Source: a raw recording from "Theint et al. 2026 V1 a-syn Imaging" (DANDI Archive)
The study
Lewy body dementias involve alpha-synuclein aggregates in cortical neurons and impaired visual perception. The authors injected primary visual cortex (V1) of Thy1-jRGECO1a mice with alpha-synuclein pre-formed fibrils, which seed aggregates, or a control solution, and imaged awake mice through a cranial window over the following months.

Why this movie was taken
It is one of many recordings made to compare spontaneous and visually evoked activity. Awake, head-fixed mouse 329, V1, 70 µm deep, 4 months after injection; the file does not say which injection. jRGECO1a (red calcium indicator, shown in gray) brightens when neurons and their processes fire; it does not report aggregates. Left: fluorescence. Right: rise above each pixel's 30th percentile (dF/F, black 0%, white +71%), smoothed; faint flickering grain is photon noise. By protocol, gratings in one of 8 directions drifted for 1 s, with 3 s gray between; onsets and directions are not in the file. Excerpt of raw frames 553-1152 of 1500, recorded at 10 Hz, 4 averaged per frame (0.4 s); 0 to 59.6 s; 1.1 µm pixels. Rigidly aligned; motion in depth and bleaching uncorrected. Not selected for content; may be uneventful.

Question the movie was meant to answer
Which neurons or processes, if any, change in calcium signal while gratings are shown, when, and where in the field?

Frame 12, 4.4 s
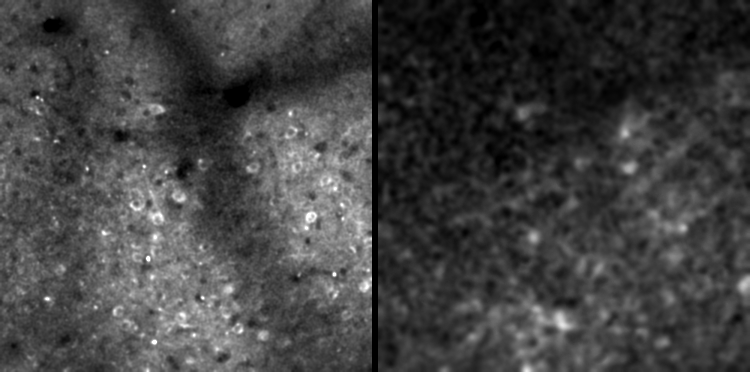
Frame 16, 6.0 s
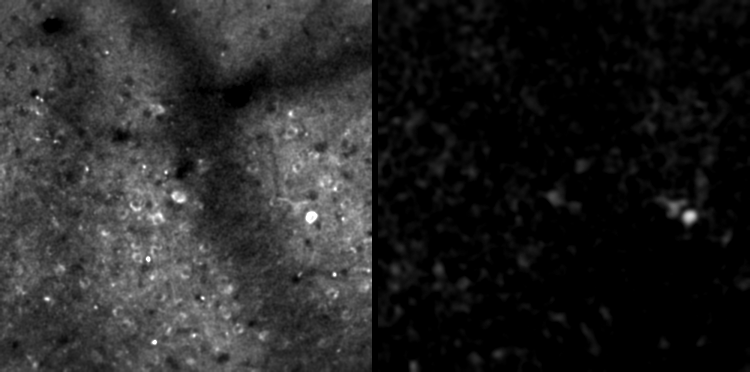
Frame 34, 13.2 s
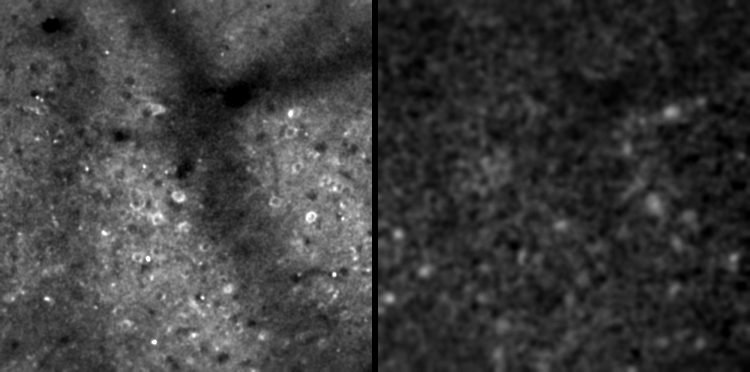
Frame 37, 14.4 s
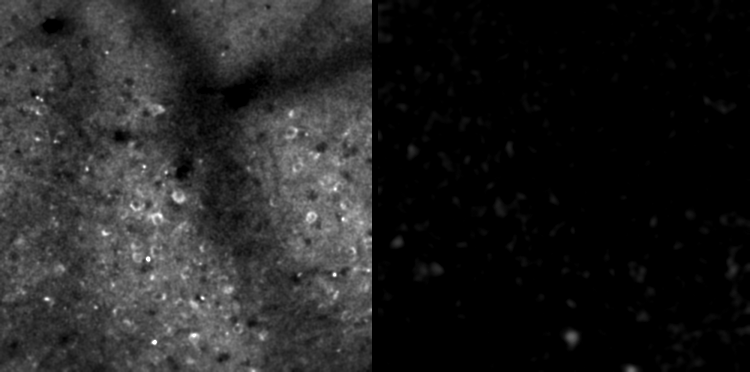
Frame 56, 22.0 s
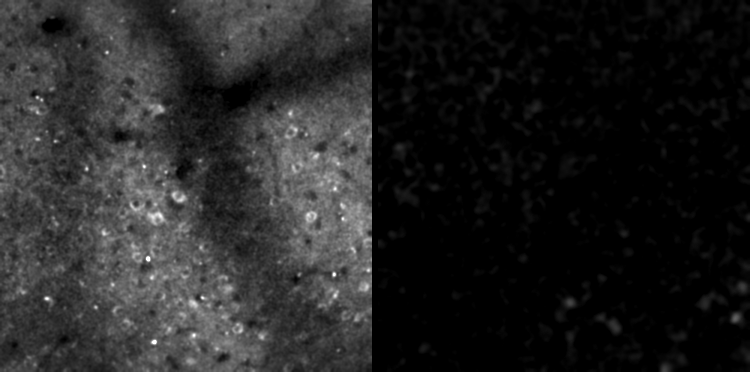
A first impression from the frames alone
The same local cluster of three neurons fires together at 3.2 s and again at 38.8 s. Seen: the small triangle of somata that brightens at 3.2 s reappears in the same three places at 38.8 s, with a fourth soma added just beside it. The notes describe both events but do not link them. Members also act without the rest: one is the leading soma at 32.8 s, and another is raised at 54.4-54.8 s. Individual activation argues against one out-of-focus structure or a patch of bright neuropil. The neuropil rise is modest at 3.2 s and large at 38.8 s, so the grouping does not depend only on a large diffuse signal. Established: mouse V1 is largely salt-and-pepper for orientation, so neighbours within a few tens of micrometres need not share tuning. Inference: this may be a local ensemble held together by shared input or recurrent connections. It could also reflect local hyperexcitability, but treatment is unknown and nothing here shows pathology. Two joint events could be chance.

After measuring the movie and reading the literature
Three neighbouring neurons co-fire twice within wider patterns
In one minute of recording from one mouse, three neighbouring neurons in visual cortex light up together twice, about 35 seconds apart, but eight of the eleven cells active both times lie elsewhere in the field and about one or two such compact trios are expected by chance, so nothing here marks the trio as a special local group.

Untested first: when the gratings appeared, their directions, running, and treatment are not in the file, so any cause below is inference.

Three round somata about 30 µm apart, low in the field, brighten together at 3.2 s and again at 38.8 s. Positions agree within about two pixels; 32-60% remains after subtracting surrounding neuropil and residual movement is at most 0.3 pixel. Each also fires without the others, and a fourth neighbour joins only the second time. The first reader saw this correctly. Averaging four raw frames merges firing up to 0.4 s apart, so finer synchrony is unknown.

Is the trio a unit? Taken alone, two joint events against 0.14 expected look special (p=0.005), but the trio was noticed among 2,053 equally compact ones. Exactly 1 of 2,053 repeats, and shuffles give one to two. Five other movies show none to five such trios, above the position shuffle in none. Two results lean the other way: a laxer threshold gives 18 repeats against 9.3 in position shuffles (p=0.055), and traces without neuropil subtraction give 110 against 19.6. The second is expected from shared local background, but a weak real local tendency cannot be excluded. A single trio with two events is too little to prove either.

What recurs is wider. Eleven of 221 cells are active both times, eight of them outside the trio, against 4.7 expected from firing rates. Among 182 cells more than 77 µm away, 8 are shared against 3.2 expected (p=0.002). Eleven cells picked at random contain a compact trio in 15% of draws, so finding one needs no local mechanism. The far-cell overlap is unusual but not extreme: top 1.75% of comparable busy pairs.

A visual cause is plausible. Population patterns recur at 4-s lags, the protocol's trial interval, in 4 of 4 grating movies and 0 of 2 dark-screen movies. Yet the two moments match best 35.2-35.6 s apart, slightly short of nine trials; similarity close to 36 s is only half as large; and this movie's onset counts are not 4-s periodic (p=0.23). I put a similar grating at about 60%, with coincidence and arousal as serious rivals.

Neighbouring V1 neurons sharing tuning is known, with a length constant near 40 µm (PMC4974656), and recurring coactive groups are described in awake V1 (PMC8376248). Nothing bears on alpha-synuclein. The source paper could not be opened.

The observation is real in this one movie; the local-ensemble reading is not supported, and nothing is left as new.

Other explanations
1. Coincidence, partly helped by busy moments (about 20%). For: compact repeat trios match the nulls at z>4 and z>5, and the moments were picked for activity. Against: far cells overlap more than firing rates predict (8 against 3.2).
2. Running or arousal recruiting many cells (about 12%). For: large neuropil rise at 38.8 s; timing slightly off the trial lattice. Not recorded, so untested.
3. Local ensemble with shared or recurrent input beyond common drive (about 6%). For: post hoc p=0.005; loose third co-activation; marginal local excess at z>3 (p about 0.05); excess without neuropil subtraction. Against: none at z>4 or z>5; correlations vanish without the two events; a ±3 frame window gives 3 against 2.5 expected (p=0.49). The background subtraction depresses the shortest-distance correlations, so a weak local effect could be hidden.
4. Neuropil, motion or one out-of-focus structure as sole cause (about 2%). Against: separate ring-shaped somata, independent events, 32-60% left after subtraction, shift at most 0.3 px.
5. Pathological hyperexcitability: untestable, treatment unknown; no evidence.

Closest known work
Nearest: PMC8376248, Long-term stability of cortical ensembles (passages opened): recurring coactive groups in awake mouse V1 layer 2/3, spontaneous and evoked, tested against circular shifts. Same kind of event; here two events that do not beat the null as a local group. Nothing is left as new.
PMC4974656, Spatial clustering of tuning in mouse V1 (passages opened): tuning similarity falls with distance, length constant about 40 µm, so neighbours can share drive. Tuning is unmeasured here.
PMC5078743, Mixed functional microarchitectures (passages opened): weak local clustering within a salt-and-pepper map; orientation measured in 3D.
PMC8643497, Cortical circuit dysfunction in alpha-synucleinopathy (passages opened): higher pairwise correlation in S1 during whisking, none when stationary; other area, known treatment.
PMC11015011, visually evoked ensembles in awake V1 (abstract only).

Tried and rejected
Hypergeometric p of 3e-6 for the 11-cell overlap ignores unequal firing rates; replaced by rate-weighted sampling, which raises the expectation from 2.7 to 4.7.
Circular shift as null for the 4-s lag is unsuitable because each phase-locked cell keeps its rhythm; replaced by permuting 1.2-s blocks.
Correlation against distance: nearest bin negative in all movies from background subtraction; not used as evidence.
Planted control: five compact triplets with 3-6 added joint events were always detected (20 runs each); a single triplet with two events is below what the field-wide test can prove.
Traces without neuropil subtraction: large local excess, confounded by shared neuropil.
Matching cells in the 85 µm and 3-month movies failed.
Processing: 4-frame averaging (0.4 s) merges firing up to 0.4 s apart and so can make staggered firing look simultaneous; the 60-s excerpt leaves only two joint events; smoothing and rigid alignment cannot create three separate somata. True synchrony below 0.4 s is untested.

